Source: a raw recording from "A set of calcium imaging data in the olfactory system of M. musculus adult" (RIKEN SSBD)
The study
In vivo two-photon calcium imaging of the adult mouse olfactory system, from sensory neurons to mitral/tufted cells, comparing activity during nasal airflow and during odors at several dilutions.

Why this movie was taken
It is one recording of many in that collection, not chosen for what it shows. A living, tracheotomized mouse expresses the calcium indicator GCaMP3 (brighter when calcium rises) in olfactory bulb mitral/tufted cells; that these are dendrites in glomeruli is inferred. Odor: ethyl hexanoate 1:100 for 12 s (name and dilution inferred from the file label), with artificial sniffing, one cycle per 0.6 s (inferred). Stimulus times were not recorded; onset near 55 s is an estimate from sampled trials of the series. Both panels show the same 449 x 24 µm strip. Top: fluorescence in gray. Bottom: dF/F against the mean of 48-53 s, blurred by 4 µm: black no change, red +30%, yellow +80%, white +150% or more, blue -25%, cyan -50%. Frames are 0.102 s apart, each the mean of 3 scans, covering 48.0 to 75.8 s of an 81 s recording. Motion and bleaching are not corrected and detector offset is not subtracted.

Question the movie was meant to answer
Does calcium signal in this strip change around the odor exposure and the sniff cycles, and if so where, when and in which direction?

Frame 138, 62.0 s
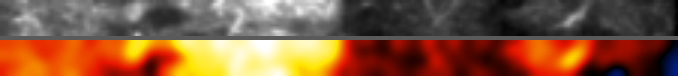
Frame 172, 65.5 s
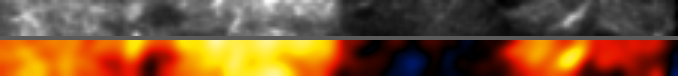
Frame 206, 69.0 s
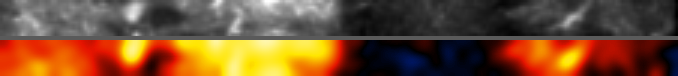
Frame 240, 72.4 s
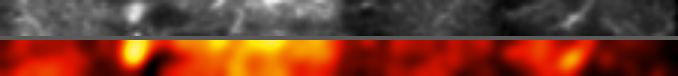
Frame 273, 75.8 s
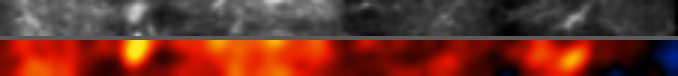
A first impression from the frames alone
Opposed calcium steps at the probable odor end: mid-strip rises while the flanks fall. About 12 s after the first response, mid-strip tufts climb from about 72% to 113% and skip their usual dip. The opposite end, oblique process and extreme end drop within the same sniff (measured in the notes). Simple loss of excitation predicts only falls. A rise at offset suggests release from inhibition driven by other glomeruli, or receptor neurons leaving depolarization block or saturation (inference). Opposite signs argue against one shared movement. The notes say three other trials at this site show the same steps. An airflow or pressure change when the valve switches is a rival cause.

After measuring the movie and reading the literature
Odor ends, one olfactory patch brightens again
In four of four trials at one site, about 12 seconds after a strong odor response began and probably as the odor was shut off, one sharply bounded patch of a mouse's olfactory bulb brightened again for about one to two seconds and shifted its timing within the sniff, for reasons these movies cannot show.

What cannot be said comes first. No movie here records the valve, tests clean air, varies odor duration, images receptor axons or blocks inhibition, so the cause is untested. The 'opposed' part also came out weak: flank means fall beyond their decline in 2 of 4 trials, and the adjoining territory's rise exceeds its own variation in none. All four trials are from one site, so the repeat is technical, not across animals.

What is seen is solid within that limit. A strong odor drives several patches of this olfactory bulb, presumably glomeruli (inference), and the mid-strip patch rises and falls with each 0.6 s artificial sniff. At 11.65-11.75 s after the first response, matching the stated 12 s exposure, it brightens again in 4 of 4 trials. In the main movie it climbs from 0.72 to 1.12 over about 0.7 s, where a sniff normally takes 0.2-0.3 s, and skips its dip. The peak is hardly higher than earlier peaks; the dips fill and the mean rises. Steps above trend are +0.14 to +0.22, against at most +0.05 at earlier cycles, and nearly every column of that patch takes part.

Two further changes occur in 4 of 4 trials. The patch's place in the sniff cycle jumps by about 90-130 degrees relative to the oblique process and stays there, and the left flank's sniff modulation falls to 22-37% of its odor level.

Could handling of the data make this? The color scale clips at +150%, but few pixels reach it here. Averaging three scans leaves about six frames per sniff. The 4 um blur softens edges by a few pixels. The baseline is fixed, and the raw gray panel shows the same rise. Sideways shifts change the patch by under 0.4%, against 9-15% seen; depth motion was not measured. The excerpt begins at 48 s and hides earlier history.

Two mechanisms remain close. Inhibition tied to other glomeruli may cut each burst short and end with the odor, as an open mouse study proposes for offset responses. Or receptor neurons may leave block as odor thins; glutamate imaging argues that output dynamics are often inherited from input. The mid-strip falls fastest when the left flank is high, only during odor, but an early burst with indicator decay would do the same. A valve-related flow change could explain part of the flank change.

Offset responses are known. The nearest opened paper is PMC13066794; what may be new is a rebound on top of ongoing excitation, with a phase step. The source paper was not found.

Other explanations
1. Receptor neurons leaving depolarization block or saturation as odor washes out (about 35%). For: strong odor; an early brief burst per sniff during odor, later phase after it, fits firing cut short by block; mitral/tufted dynamics can be inherited from input (PMC8059884). Against: the neighboring territory, which collapsed fastest, has no rebound beyond its null. Test needed: receptor-axon imaging. Not separable here.

2. Valve, pressure or airflow change (about 12%). For: no flow record; flank modulation falls in 4 of 4 trials, and _6 nearly flattens for about 1.5 s. Against: a flow change would have to raise one territory's cycle mean and shift its phase lastingly, not its neighbors'. Flank rhythm persists, reduced, in three of four. It could well explain part of the flank change. Test needed: blank-air switch.

3. Pure phase slip (about 8%). The phase does jump in 4 of 4, so it contributes to the filled trough. Against: it would not raise the cycle mean by 0.14-0.22 above trend over two cycles.

4. Motion, focus, clipping or splice (under 5%). Lateral shifts are far too small in effect for the mid-strip (under 0.4% against 9-15%). Depth motion was not measured directly; a rise filling one territory with sharp edges argues against it. Small flank values are less safe.

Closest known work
Nearest: PMC13066794 (opened). Two-photon Thy1-GCaMP6f mouse glomeruli with ON and OFF responses anticorrelated; discusses rebound excitation after suppression and ON excitation turning to OFF activation or inhibition, and proposes release from inhibition. Same: glomerular calcium changes at odor offset, same proposed cause. Differs: population-level analysis; here one strongly excited territory is followed sniff by sniff. Left as possibly new: rebound on top of ongoing excitation, and the abrupt phase step.

PMC3578271 (opened): juxtaglomerular cells with calcium rises at offset, latency tracking odor duration. Differs: interneurons, OFF-only cells.

PMC6397952 (passages opened): mitral/tufted cells selective for concentration decrements between sniffs. Differs: spikes, no glomerular imaging.

PMC8059884 (passages opened): glutamate and calcium dynamics closely matched; a counterweight to lateral inhibition.

PMC3610170 (passages opened): in awake mice, apparent offset responses can come from sniff bursts; artificial sniffing reduces that confound here.

PMC4633092: not available.

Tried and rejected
Opposed steps as a rule: rejected, beyond trend in only 2 of 4 trials. Next-territory rise: rejected, 0 of 4 beyond null. Movie _9: not in the list. Choosing the step by the mid-strip maximum risks selection bias, so it was repeated at cycle boundaries tied to the last trough. The first _8 map was one sniff early and was remade. Gradual phase drift as the cause of the later phase: rejected, the change is a step. Peak-to-trough amplitude per cycle fell outside its null only in some regions and trials; the rhythm-locked amplitude is clearer. Onset amplitude not compared: the display clips at +150%. The bright spot near pixel 135 cycles on its own over seconds, goes up or down by trial, and was excluded.

